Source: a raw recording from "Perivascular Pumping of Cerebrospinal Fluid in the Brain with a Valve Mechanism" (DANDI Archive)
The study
The authors used two-photon microscopy in living mice to image penetrating branches of the middle cerebral artery at two depths (0 and 100 µm), with air puffs to the whiskers to engage the blood-flow response to neural activity. They ask how arterial wall motion could relate to movement of cerebrospinal fluid along the spaces around these vessels.

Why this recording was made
It is one of many in the collection and was not chosen for what it shows, so it may be uneventful. It shows female C57BL/6JRj mouse 312, 80 days old, recording 10, in one grayscale panel. FITC dye in the blood makes vessel lumens bright, so lumen width reports vessel diameter; the vessel wall and surrounding fluid are not labelled. The round profile near the centre is the penetrating artery in cross-section; other vessels lie around it. Depth is 100 µm by session name (the stock description says 0 µm). Baseline 0-30 s, air puffs 30-60 s, no stimulus 60-89 s (protocol timing). Each of 178 frames averages 57 raw frames (0.5 s), so heartbeat pulsation is not resolved. Contrast is fixed; motion and bleaching are uncorrected. Scale is not recorded; the picture may be rotated or mirrored.
Question the recording was meant to address: does the artery's lumen diameter change between baseline, whisker stimulation and the period afterwards, and if so how and when?

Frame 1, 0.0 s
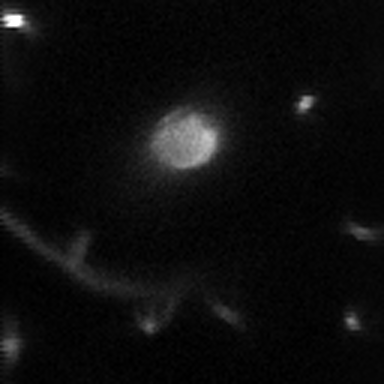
A penetrating branch of the middle cerebral artery carries blood from the cortical surface down into the tissue, and here it is cut across as one broad, nearly round lumen filled with FITC-labelled plasma. Its unlabelled wall, an endothelium wrapped in ring-like smooth muscle, sets the lumen's width, so the edge of the dye reports how contracted that muscle is. Much narrower profiles around it are probably capillaries passing through the plane, and a long thin vessel with short side branches runs within the plane. The dark surroundings hold neurons, glia and the perivascular fluid space, none of them visible.

In other work, whisker stimulation excites barrel cortex, and signals from neurons, astrocytes and endothelium relax arteriolar smooth muscle within a second or two, raising local flow. The same muscle also drifts through slow spontaneous vasomotion, at around 0.1 Hz. Wall movement of either kind could displace the surrounding fluid.

The artery is now in its unstimulated state, open and perfused, with its resting tone unknown from one frame. A dimmer crescent along one side of the lumen probably reflects a tilted vessel, or wall or tissue movement within the half-second average, so diameter changes should be judged across several axes.

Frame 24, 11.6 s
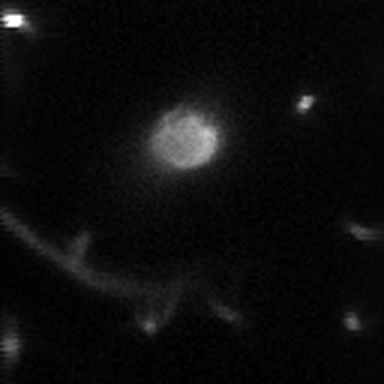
The artery holds a nearly steady resting tone through the first third of the baseline. Its lumen widens slowly by about 3% between 0 and 10 s, fairly evenly around the rim, and gives back about 1% by 11.6 s. Smooth muscle tension and blood pressure are therefore close to balance, with a small, slow drift in tone. About one cycle of 0.1 Hz vasomotion would fit in this interval, but the drift is gradual and no regular cycle stands out from it.

The dimmer crescent stays on the same side of the lumen throughout. That favours a fixed cause, probably a tilted or bending vessel, over a passing tissue movement, although motion repeating with every heartbeat or breath would also look constant after averaging. A bright band on the neighbouring flank is equally constant. The small vessels nearby stay in place, so the tissue has not shifted noticeably in the plane, and this stretch can serve as a reference for the whisker response.

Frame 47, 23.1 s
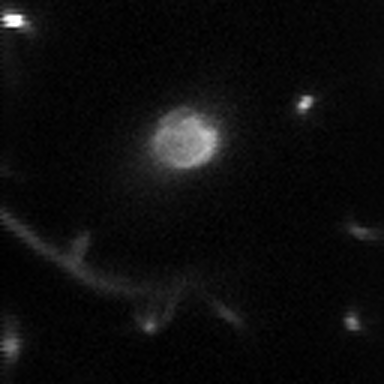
The artery holds its resting calibre through most of the remaining baseline, easing inward by only about 2% from 11.6 to 23.1 s. Its smooth muscle is regaining at most a trace of tone, and this slow return completes the small drift that widened the lumen around 10 s. Roughly another cycle of 0.1 Hz vasomotion would fit here, and again none stands out. If the muscle has a rhythm, it is slower than that and within about 1-2% of the mean width.

The dimmer crescent keeps its position, and its brightness relative to the core wavers from frame to frame without a lasting change. A tilted or bending vessel therefore remains the simplest explanation. The flicker in its boundary probably comes from noise, small movement, or changes in how pulsation averages within each frame. The bright core alone would be a misleading measure of diameter; the outer edge should be followed once the puffs begin.

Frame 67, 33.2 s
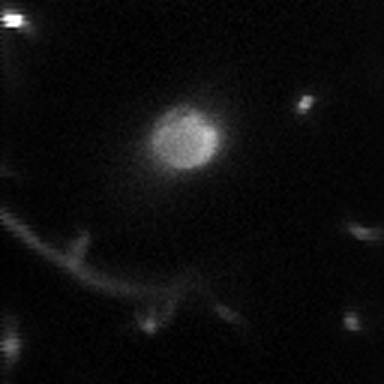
The artery begins to dilate at the very end of this interval, about 3 s after the scheduled onset of the puffs. It stays at baseline width from 23 to 32.7 s, apart from a dip of about 1% near 28 s that recovers before 31 s. At 33.2 s its outer edge steps outward by about 2-3% of the diameter, with every flank taking part and the crescent flank moving most. Ring-like smooth muscle is probably starting to lose tension under signals from the stimulated cortex. In other work, penetrating arterioles often begin to widen within 1-2 s of whisker stimulation; the puff times here come from the protocol, so the true delay may be shorter than 3 s.

The crescent blends partly into the core at 33.2 s, so the core alone would exaggerate the step, but the outer edge moves too. A thin segment beyond the neighbouring in-plane vessel fades briefly at 28.2 and 33.2 s and recovers between; passing red cells or small movements in depth could explain that.

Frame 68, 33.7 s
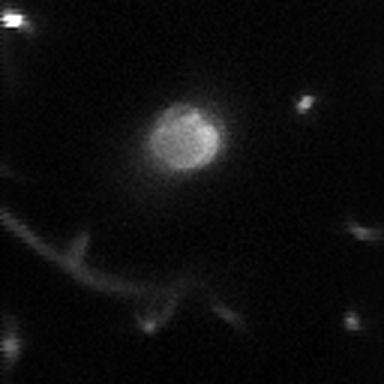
The artery is now dilating rapidly, about 3.7 s after the scheduled start of the whisker puffs. Within this half second it widens by a further 5-6%, reaching about 8% above its baseline diameter, at a rate near 11% per second. The outer edge moves out on all sides, most on the crescent flank and less opposite it. A sideways shift of the tissue would move opposite edges the same way, so this is true widening. Ring-like smooth muscle is probably losing tension quickly and letting blood pressure push the wall outward.

The step is more than seven times the frame-to-frame scatter of the baseline, so flicker cannot explain it. The in-plane vessel and its branches keep their brightness, which argues against a change of depth exposing a wider section of a tilted artery. The timing, a few seconds into the puffs after a steady baseline, fits a neurally evoked response, although this one event cannot exclude a coincident spontaneous relaxation.

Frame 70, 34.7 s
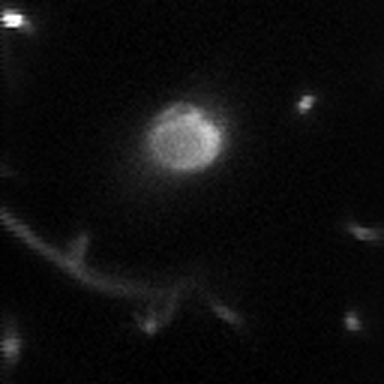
The artery keeps widening but more slowly, rising from about 8% above baseline at 33.7 s to about 12% at 34.7 s. The outer edge moves outward on all sides, several times farther on the crescent flank than on the weakest-moving flank. Smooth muscle is probably relaxing under signals from the stimulated cortex, letting blood pressure stretch the wall. In other work, dilations evoked by brief neural activity take one to three seconds to peak and can reach 20% or more (PMC7441569), so this speed and size are typical.

The small vessels on the bright-band side shift away from the artery by less than 1% of its diameter, while the in-plane vessel stays put. The widening wall may be pressing gently on the tissue. It would also press on the perivascular fluid, but this movie cannot show whether that fluid moves.

The centre of the lumen dims by a few percent beside a bright band that was already present at rest. Red cells exclude the dye and tend to travel centrally, so more cells there could explain the dimming.

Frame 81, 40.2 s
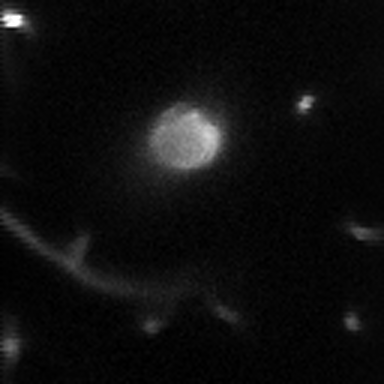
The artery peaks about 13% above its baseline diameter at 35.7 s and then begins to narrow while the scheduled puffs continue. The lumen draws in steadily, to about 10% by 39 s and 9% by 40.2 s, with all flanks moving inward. Smooth muscle has probably begun to regain tone, so the response is already waning. In other work, whisker stimulation lasting 30 s gave a rapid dilation followed by a progressively larger one (PMC9780254), and this artery is moving the other way. The cortex may be adapting, or the puffs may act as a brief event rather than a continuous drive.

The in-plane vessel's side branches dim abruptly by about 15% between 39.7 and 40.2 s. The artery's narrowing has no matching step, so whatever dims those branches, a small movement in depth or altered red-cell content, is not what makes the artery narrower.

The bright band persists on the same flank as in the baseline. That lopsidedness argues against a simple plasma layer around the wall; a tilted vessel or uneven red-cell flow fits better.

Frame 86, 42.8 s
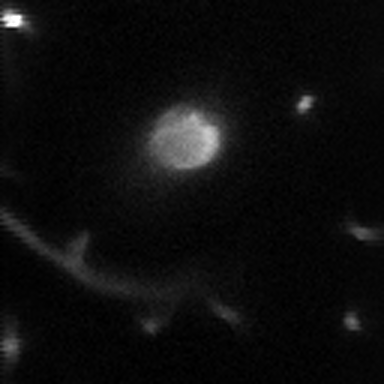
The artery is clearly regaining tone while the scheduled puffs continue. Its lumen narrows from about 9% above baseline at 40.2 s to 5-6% at 42.8 s, having lost half of its peak gain about 6-7 s after the peak. All flanks draw in; the crescent flank retreats most, as it had advanced most. Ring-like smooth muscle tightening around the whole vessel, with a wall freer to move on one side, would produce this pattern.

The crescent dims as its outer edge retreats. The in-plane vessel's branches stay dim but change little over these frames, while the artery narrows smoothly, so a movement in depth is unlikely to be the main cause. The dilation therefore behaves as a transient that wanes before the puffs are due to end. Falling neural drive, loss of dilator signals or the muscle's own myogenic response to stretch could each restore tone; this movie cannot separate them.

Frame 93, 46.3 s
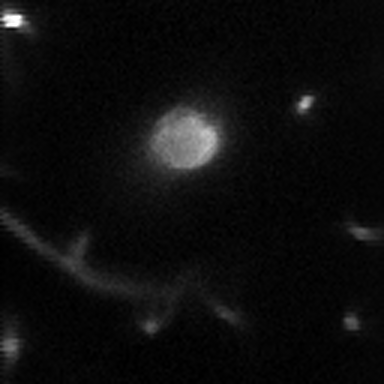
The artery continues to recover its resting tone about 16 s into the scheduled whisker puffs. Its lumen narrows from 5-6% above baseline at 42.8 s to 2-3% at 46.3 s, a steady inward march with little wavering, and every flank lies closer to its resting position. Most of the dilation has now gone without the end of stimulation to trigger it. Smooth muscle has probably regained nearly all of its tension, because the drive that relaxed it has faded or been opposed.

The crescent dims relative to the core as the lumen narrows, moving back toward its baseline appearance. The in-plane vessel's branches become slightly brighter again, without any break in the artery's smooth return. That separation again points to a real change of calibre rather than a different level of a tilted vessel entering the plane.

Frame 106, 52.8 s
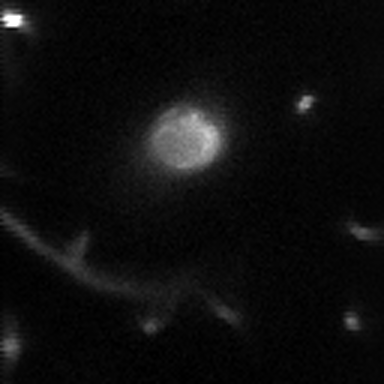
The artery first completes its recovery, then dilates a second time while the scheduled puffs continue. Its lumen returns to within about 1% of baseline between 48 and 51 s, so the first response has ended. It then begins to widen at 52.3 s and reaches 7-8% above baseline at 52.8 s. The outer edge moves out on nearly all flanks, most on the crescent and bright-band flanks and least obliquely opposite them. Smooth muscle is probably losing tension abruptly again, with a sharp onset much like that of the first dilation. Renewed cortical drive, perhaps from another puff or from movement or arousal, would fit; a spontaneous relaxation is also possible.

The bright plasma band lies on its usual flank, as it did at rest, so it is a standing feature of this lumen rather than a sign of dilation. The nearby capillary-sized profiles stay close to their places, so the artery has not simply slid sideways.

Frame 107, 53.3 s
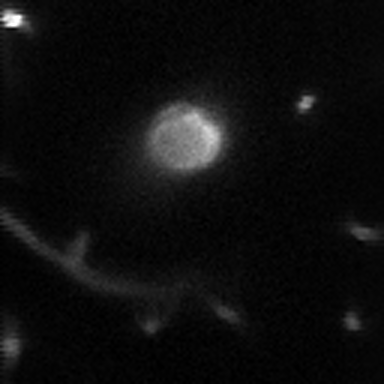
The artery widens rapidly, from 7-8% to almost 13% above its baseline diameter within this half second, so a second strong dilation is under way. All flanks move outward, the crescent flank most. A sideways slide of the vessel would pull one side in, so this is a true increase in calibre. Ring-like smooth muscle is probably relaxing about as fast as it did at the first onset, near 10% per second. Such a steep rise is unlike the slow drift seen in the baseline, which makes ordinary vasomotion a weak explanation; a new burst of cortical or arousal-related drive fits better.

The crescent becomes broader as its outer edge advances. The in-plane vessel's branches dim at about the same time, so a small movement in depth may accompany this event and could exaggerate the lopsided part of the widening, but it would not easily push out every side. The bright plasma band stays on its usual flank, which favours fixed geometry or uneven red-cell flow over a uniform plasma layer.

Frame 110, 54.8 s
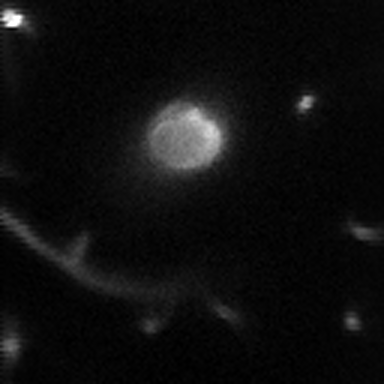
The artery reaches its widest point of the recording so far, about 15-16% above baseline at 54.3 s, and has just begun to ease back by 54.8 s. The second dilation is larger than the first, which peaked near 13%. It takes about 2 s from onset to peak, so smooth muscle relaxes quickly and then begins to regain tension with almost no plateau. As before, the crescent flank has moved farthest, by about a quarter of its local radius, while the opposite flank has moved by about a tenth. The wall may be less tethered there, or the artery may be tilted.

The small vessels on the bright-band side again shift away from the artery by one or two percent of its diameter, as they did at the first peak. The widening artery may therefore be displacing the tissue slightly.

The far part of the in-plane vessel and its branches are fainter than at rest, so a small depth movement or altered red-cell content may accompany the dilation.

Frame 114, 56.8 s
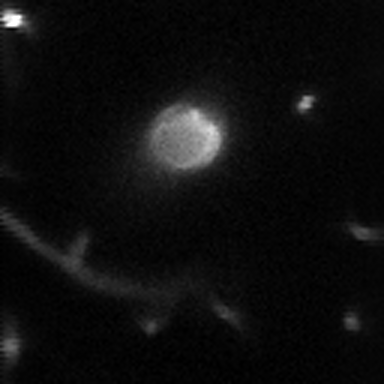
The artery is regaining tone before the puffs are scheduled to end at 60 s. Its lumen narrows steadily from about 15% above baseline at 54.8 s to 14% at 55.8 s and 12% at 56.8 s. All flanks draw in, though unevenly, so the change is neither a sideways shift nor noise. Smooth muscle is probably tightening again as the second burst of dilator drive fades, at a rate similar to the start of the first recovery.

The crescent flank, which moved out most at both onsets, is also among those that retreat most. That repetition suggests either a wall that is freer to move there, perhaps less tethered by tissue, or a tilted artery changing its section as it changes width. The in-plane vessel's branches stay dim and nearly constant during this narrowing, so a progressive movement in depth is not needed to explain it.

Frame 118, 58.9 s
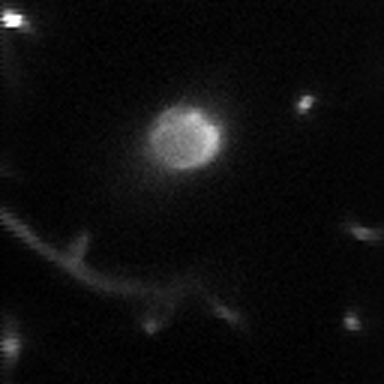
The artery continues to narrow while the puffs are still scheduled, from about 12% above baseline at 56.8 s to 8-9% at 58.9 s. Nearly all flanks draw in, with the largest retreat on the flanks that had moved out most. Smooth muscle is probably regaining tone, and nearly half of the second widening has gone within 5 s of its peak. Because this begins before the scheduled end at 60 s, the end of stimulation cannot be its trigger. A response that wanes on its own fits, as it did after the first dilation.

The crescent blends into the core by 58.9 s, so the core boundary is again a poor guide to diameter. The neighbouring small vessels drift back toward their resting places as the artery shrinks, and the in-plane vessel's branches hardly change, so real narrowing explains these frames better than a slide or a movement in depth.

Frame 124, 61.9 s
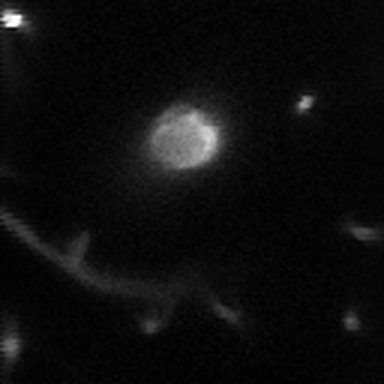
The artery goes on narrowing across the scheduled end of the puffs at 60 s, from 8-9% above baseline at 58.9 s to 6% at 61.9 s. The pace shows no break at 60 s, so the end of stimulation neither triggers nor visibly hastens the return of tone. Smooth muscle is probably completing a recovery that began soon after the second peak, as dilator signals fade. In other work, arterioles often take several seconds to recover after brief stimulation, and about seven seconds have passed since that peak.

The bright core looks smaller and notched because the crescent separates from it again, clearly from 59.9 s onward. The outer edge is retreating too, but more gently than the core suggests. The in-plane vessel's small branches remain dim, without a change that would account for the artery's smooth narrowing.

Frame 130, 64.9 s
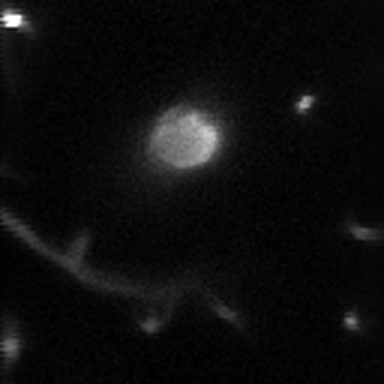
The artery has nearly recovered about 5 s after the scheduled end of the puffs. Its lumen narrows from about 6% above baseline at 61.9 s to 3-4% at 64.9 s, with the crescent flank still the most displaced and the opposite flank already back at its resting position. Smooth muscle is probably approaching its resting tension as the remaining dilator signals clear. The second recovery has the same form as the first, fastest soon after the peak and slowing as baseline nears, although here its last part falls after stimulation.

No new dilation appears at the end of the puffs, so this artery gives no visible response to their offset. The crescent partly blends into the core by 64.9 s without any widening, so a changing section of a tilted vessel or shifting red-cell flow probably explains that internal change.

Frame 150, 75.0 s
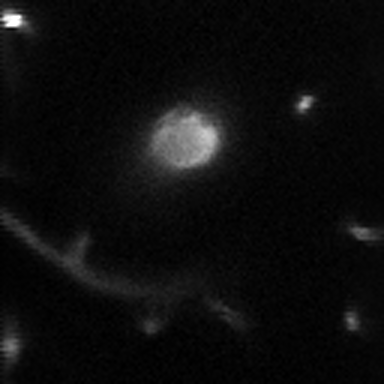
The artery finishes most of its recovery by about 66 s and then holds a steady calibre about 2% above baseline through 75 s. Smooth muscle tension and blood pressure are again in balance, at a tone very slightly lower than before the puffs. What remains of the widening sits mainly on the crescent and bright-band side, so a small residual relaxation or a slight change in how the tilted vessel is sectioned could both account for it. No regular vasomotion appears during this plateau; the width varies by only a few tenths of a percent.

The in-plane vessel's side branches, which had brightened toward their baseline level by about 66 s, dim again by 75.0 s. The artery's width does not change with them, so fluctuations in those branches, from small depth movement or from red cells, can occur without altering the measured calibre.

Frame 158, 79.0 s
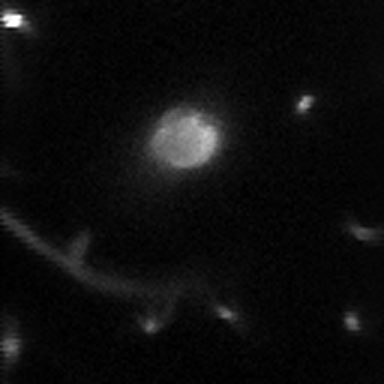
The artery keeps the same calibre, about 2% above baseline, nearly 20 s after the scheduled end of the puffs. Its smooth muscle is neither regaining nor losing visible tone, which suggests that it has settled close to its resting state. The crescent widens and the core becomes more notched without a matching change in diameter.

The clearest change is in a capillary-sized branch beyond the in-plane vessel: it appears as a faint streak until about 77.5 s, then as a brighter, compact spot at 78.5-79.0 s. The in-plane vessel's side branches also become clearer while the vessel at the field's edge dims, so a slight depth shift, cutting these vessels at different levels, is the likeliest explanation. A plasma-rich gap between slowed red cells could also brighten one branch, but would not by itself explain the others. The artery's steady width through this event shows that its calibre reading is not very sensitive to such a shift.

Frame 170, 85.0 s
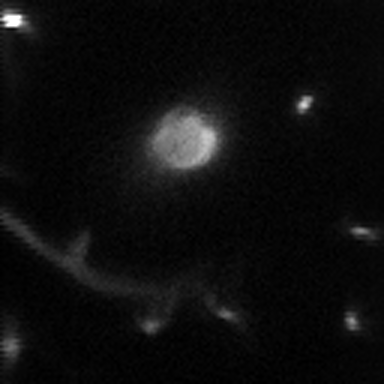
The artery is almost back at its resting width 25 s after the scheduled end of the puffs. Its lumen stays about 2% above baseline until about 84 s and lies about 1% above it at 85 s. Smooth muscle has therefore restored nearly all of its resting tone, and any remaining relaxation is close to the slow drift seen before stimulation. A small residue of this kind may be slowly clearing dilator signal or ordinary spontaneous drift; one trial cannot decide.

Dyed plasma is brighter on one flank beside a dimmer centre, as it has been since the baseline, and the notch in the core softens without any widening. Uneven red-cell flow or a tilted vessel explains this standing pattern.

The capillary-sized branch beyond the in-plane vessel changes between a compact spot and a streak, but stays brighter than it was before 78 s. A lasting, slight change of level or more dyed plasma in that branch would fit.

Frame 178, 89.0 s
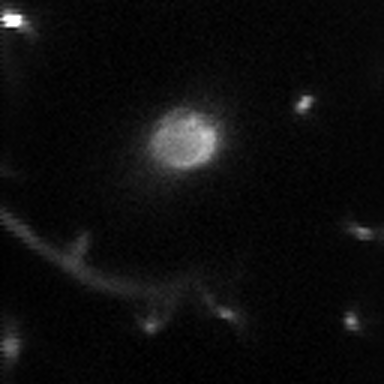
The artery ends the recording at its baseline width. Its lumen narrows by the last 1% or so between 85 and 87.5 s and then stays within 0.5% of the baseline mean, so smooth muscle has regained its full resting tone. The trial therefore contains two clear, transient dilations within the scheduled puff period, peaking near 13% at 35.7 s and near 15-16% at 54.3 s, each followed by recovery. The first fits a whisker-evoked response. The cause of the second is less certain, and repeated trials with recorded puff times would be needed to settle it.

One capillary-sized vessel at the edge of the field changes from a compact profile to a slanting streak by 86.5-87.5 s, then becomes compact again by about 88 s and lengthens slightly at 89.0 s. Its neighbour barely changes, so red cells and plasma moving through an oblique capillary could explain this, as could a slight depth movement to which such a vessel is especially sensitive.

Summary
A penetrating artery supplies blood to cortex, and tension in its ring-like smooth muscle sets its width. FITC-labelled plasma fills the lumen, so the dye's outer edge reports calibre. Through the baseline the width drifted by only 1-2% around its mean, with no clear 0.1 Hz vasomotion. The artery began to dilate at about 33.2 s, some 3 s after the scheduled puff onset, and peaked about 13% above baseline at 35.7 s. It then narrowed steadily and was within about 1% of baseline by 48-51 s, with the puffs still scheduled. A second dilation began at 52.3 s, peaked near 15-16% at 54.3 s and waned without a break across the scheduled end of the puffs. The artery was 6% wide of baseline at 61.9 s, about 2% from 66 to 84 s, and at baseline by 87.5 s. Both dilations rose in 2-3 s and lost half their gain in about 5-7 s.

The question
Yes. The lumen changed diameter, as two transient dilations rather than one sustained one, and it recovered fully by the end. All flanks moved outward at both peaks and the neighbouring vessels moved far less than the wall, so a sideways slide cannot explain it. Branch brightness, which is sensitive to depth, did not change during the first dilation, and later changed without matching steps in diameter. The first dilation is probably whisker-evoked: in four other recordings made with this protocol, from three other mice and from this mouse nearer the surface, arteries also widened or widened further at about 32-33.5 s. The second is less certain, because later dilations in those recordings came at differing times. It could follow another puff, movement, arousal or a spontaneous relaxation. Puff times come from the protocol, and smooth muscle and neurons were not imaged, so the cause is inferred.

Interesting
1. The first response faded almost completely while puffs were scheduled, then a larger one followed about 19 s later. In other work, 30 s of whisker stimulation gave a rapid dilation and then a progressively larger one (PMC9780254), so this artery differs. The puffs may act as separate events, or the cortex may adapt and then be driven again by movement or arousal. Confidence is high in the two peaks and low in the cause of the second. Recorded puff times, behaviour and neuronal calcium imaging would test it.

2. The wall moved unevenly. At both peaks the crescent flank advanced by about a fifth to a quarter of its radius and the opposite flank by about a tenth. Its wall may be less tethered, which would displace perivascular fluid unevenly, or the artery may be tilted. Small vessels on the bright-band side also shifted away from the artery by one or two percent of its diameter at each peak, so the dilation may push on tissue. In simulations with compliant brain tissue, dilation exchanges far more perivascular fluid than heartbeat pulsation does (PMC7441569). Confidence is high in the asymmetry and low to moderate in its cause. Labelled wall and perivascular space, imaged as fast volumes, would test it.

3. Dyed plasma was brightest along one flank throughout, including the baseline, while the centre dimmed by a few percent during each dilation. The band is therefore a standing feature rather than a sign of widening. Red cells may travel off-centre near a bend or branch, or the optics may favour that side. Confidence is high in the pattern and low in the mechanism. Labelled red cells, line scans and a depth stack would test it.

